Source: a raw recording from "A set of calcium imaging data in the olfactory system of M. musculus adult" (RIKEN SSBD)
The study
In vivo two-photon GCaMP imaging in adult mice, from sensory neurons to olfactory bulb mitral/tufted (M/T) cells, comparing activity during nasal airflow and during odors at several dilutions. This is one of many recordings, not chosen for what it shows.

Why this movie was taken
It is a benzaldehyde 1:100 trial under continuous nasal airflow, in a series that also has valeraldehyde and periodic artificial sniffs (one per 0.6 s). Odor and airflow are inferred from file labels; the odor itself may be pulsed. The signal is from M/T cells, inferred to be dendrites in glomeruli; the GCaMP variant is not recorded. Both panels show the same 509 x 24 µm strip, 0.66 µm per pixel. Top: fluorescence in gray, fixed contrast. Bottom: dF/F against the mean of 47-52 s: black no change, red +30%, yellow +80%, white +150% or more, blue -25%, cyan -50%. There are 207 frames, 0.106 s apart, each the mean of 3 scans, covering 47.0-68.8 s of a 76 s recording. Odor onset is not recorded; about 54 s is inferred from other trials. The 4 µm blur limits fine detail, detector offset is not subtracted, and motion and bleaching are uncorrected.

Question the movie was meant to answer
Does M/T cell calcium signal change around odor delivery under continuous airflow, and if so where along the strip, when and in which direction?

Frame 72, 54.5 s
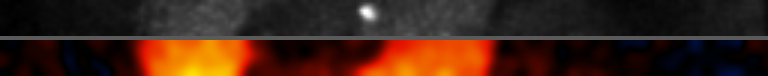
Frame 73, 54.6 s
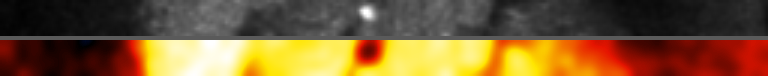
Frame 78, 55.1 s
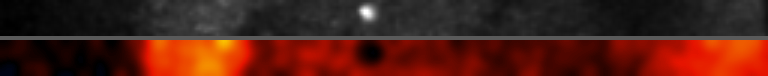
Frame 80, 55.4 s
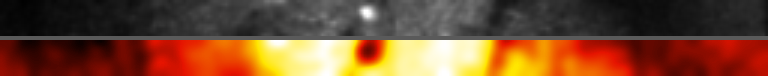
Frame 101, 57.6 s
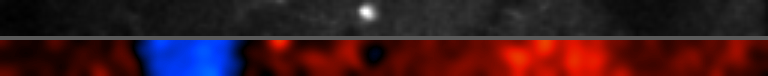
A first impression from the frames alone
The strongest early responder turns to suppression abruptly, around the second wave, instead of simply decaying. This domain reaches about 130-150% at 54.6 s and still holds about 50% at 55.1 s and 35-40% at 55.4 s, when neighbouring domains peak for the second time. By 55.7 s it is below baseline, and apart from a brief rise near 56.0 s it stays low. The slow decline followed by a fast drop suggests that something new arrives with the second pulse: delayed inhibition of this tuft, depolarisation block, or benzaldehyde silencing its flow-sensitive sensory axons. GCaMP unbinding alone should give a smooth decay. A weak second excitation could have propped up the signal at 55.3-55.4 s and made the drop look sharper.

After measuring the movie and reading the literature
Strong odor start, then shutdown, in one glomerulus
One patch of smell-relay cell dendrites fires strongly to the first puff of benzaldehyde and within about a second falls below its resting level; the sudden look of the fall can be explained by a small second response on a smooth decline in both continuous-airflow trials, but a true switch-off is not excluded.

Under continuous airflow and benzaldehyde, the strip shows about ten activity pulses, one per 0.62 s. One domain behaves differently. It is among the first to respond, peaks at 54.6 s, still stands at about a third of its peak half a second later, crosses below baseline between 55.57 and 55.68 s, and stays mostly suppressed with small upward pulses on the low level. The first reader's description is right, except that other domains reach higher peaks. The sequence appears in 3 of 3 benzaldehyde trials and in neither continuous valeraldehyde trial; the periodic valeraldehyde trial shows a milder decline. All trials appear to image one field, so this is one glomerulus, and being a glomerulus is itself inferred.

Does the second pulse bring something that shuts the domain down? In other domains the signal falls with a time constant of about 0.2 s, so the slow first second implies continuing drive. A small input at each pulse on a smoothly declining drive reproduces the shoulder and quick fall in 2 of 2 continuous-flow benzaldehyde trials. Adding a sudden stop gains nothing there, sometimes by a narrow margin. Simulated stops were found in 36 of 36 runs, so that result carries weight. On this reading the shoulder is excitation and the drop is its end on a falling floor, a possibility the first reader named.

Two results oppose this. The single periodic-airflow benzaldehyde trial prefers a stop unless its second input is allowed to be larger and earlier. And if the small pulses are stray light from neighbors and are regressed out, a stop is preferred in 3 of 3 trials, weakly in one. That regression would also remove real synchronous input and gives implausible weights, so it does not settle the matter, but it lowers my confidence to about 65%.

What is seen is the time course. What is untested is the cause of the suppressed floor. Glutamate imaging found biphasic and adapting inputs, more adapting at higher concentration in many glomeruli, with M/T suppression mostly matched by lower glutamate, which favors reduced sensory drive. Work on sensitive M/T glomeruli favors inhibition. These movies cannot separate them. Single-pulse trials, or sensory-axon imaging in the same glomerulus, would.

The source paper could not be opened. An early responder that turns to suppression over repeated samples is a case of a known class; a switch locked to the second pulse is possible, not shown.

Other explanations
1. Single smooth GCaMP decay, no second input. Against: fixed tau 0.2 s fails (rss 0.99 v 0.09 with free tau 0.94 s); about 20 AICc units worse than with pulses. Very unlikely.
2. Inhibition or silencing delivered with pulse 2. For: apparent drive goes from about +0.4 to -0.5 in about 0.2 s just after pulse 2 (trial 81); trial 83 prefers a stop; neighbor-corrected traces prefer a stop in 3 of 3 trials, at 55.34, 55.49 and 55.37 s, i.e. 0.06-0.14 s after pulse-2 half-rise. Against: not preferred in the uncorrected traces of 80 and 81, where such stops should be detected; trial 80 corrected is only 2 units and reverses for decay + stop; later pulses add net signal in A. About 25-30%.
3. Out-of-focus signal from neighbors supplies the pulses in A. This matters because it would remove the second input that my account needs. For: neighbor traces explain 92-94% of the late variance of A; pulses are larger near B. Against: synchronous real input gives the same correlation; the largest weight falls on the dim domain L (0.46, 0.52), not a physical blur weight; pulses are only 0.05 in trial 83 although neighbors pulse strongly. Not settled; about 30% as the main source.
4. Motion, focus, bleaching. Against: small shift, equal F0 in repeats, and airflow modulation of A recovering to SD 0.30 in trial 83. Under 3%.
5. Depolarisation block, GABA release, or silenced flow-sensitive axons for the floor: not separable. In trial 83 A's rhythm shrinks from SD 0.28 to 0.03 during odor and returns (0.30), as any of them predicts.

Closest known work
Nearest: PMC8059884 (opened in passages). Glutamate onto M/T dendrites over successive inhalations facilitates, adapts or is suppressed; biphasic excitation + suppression in 3.5% (26/748) of glomerulus-odor pairs; raising concentration can turn steady inhalation-locked transients into strongly adapting ones; M/T calcium suppression nearly always comes with glutamate suppression. Same: response class and repeated-sample time scale. Differs: glutamate imaging, inhalations rather than pulsed activity in continuous airflow.
PMC11908152 (opened in passages and Results): sensitive M/T glomeruli are often non-monotonic with concentration, benzaldehyde included; the authors say this is not rapid adaptation. Differs: across concentrations, not successive pulses.
PMC12236928 (opened in passages): early glomeruli drive their M/T cells, later ones are suppressed by lateral inhibition. Differs: here an early responder is suppressed later.
PMC5890244 (opened in passages): strongest ligand gives a stereotyped early transient, then diverse responses.
PMC4585128 (abstract only): habituation after 30 s odor, title attributes it to reduced peripheral input; far slower.
Left as new: only this glomerulus-odor example under continuous airflow, and an unproven pulse-2-locked switch.

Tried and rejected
- 14-px slices of A, to see if areas with different time courses were mixed: center slices agree; the edge next to B shows more of B's pulses.
- Extrapolating the first six frames: in trial 81 the data exceed the extrapolation by up to 0.22 at 55.46 s, but in trial 80 the fit is degenerate, so it was not used.
- A plateau-then-off model without later pulses: worse than exponential + second input in trials 80/81.
- Windows of 14 and 24 frames, tau 0.15/0.20/0.25 s, narrower region, no linearisation: smooth + equal pulses stays ahead of stops in trials 80/81 and behind in 83.
- Subtracting neighbors by regression reverses the ranking; kept as evidence against me, not as a validated correction.
- Bright-spot tracking in valeraldehyde trials is contaminated by the strong response beside the spot.
- Projection, averaging, excerpting: each frame averages 3 scans (0.106 s), so a 0.2 s transition is only two frames and its sharpness is barely resolved; averaging cannot create the sign change. The excerpt omits 68.8-76 s, so recovery of A is not seen in trials 80/81.

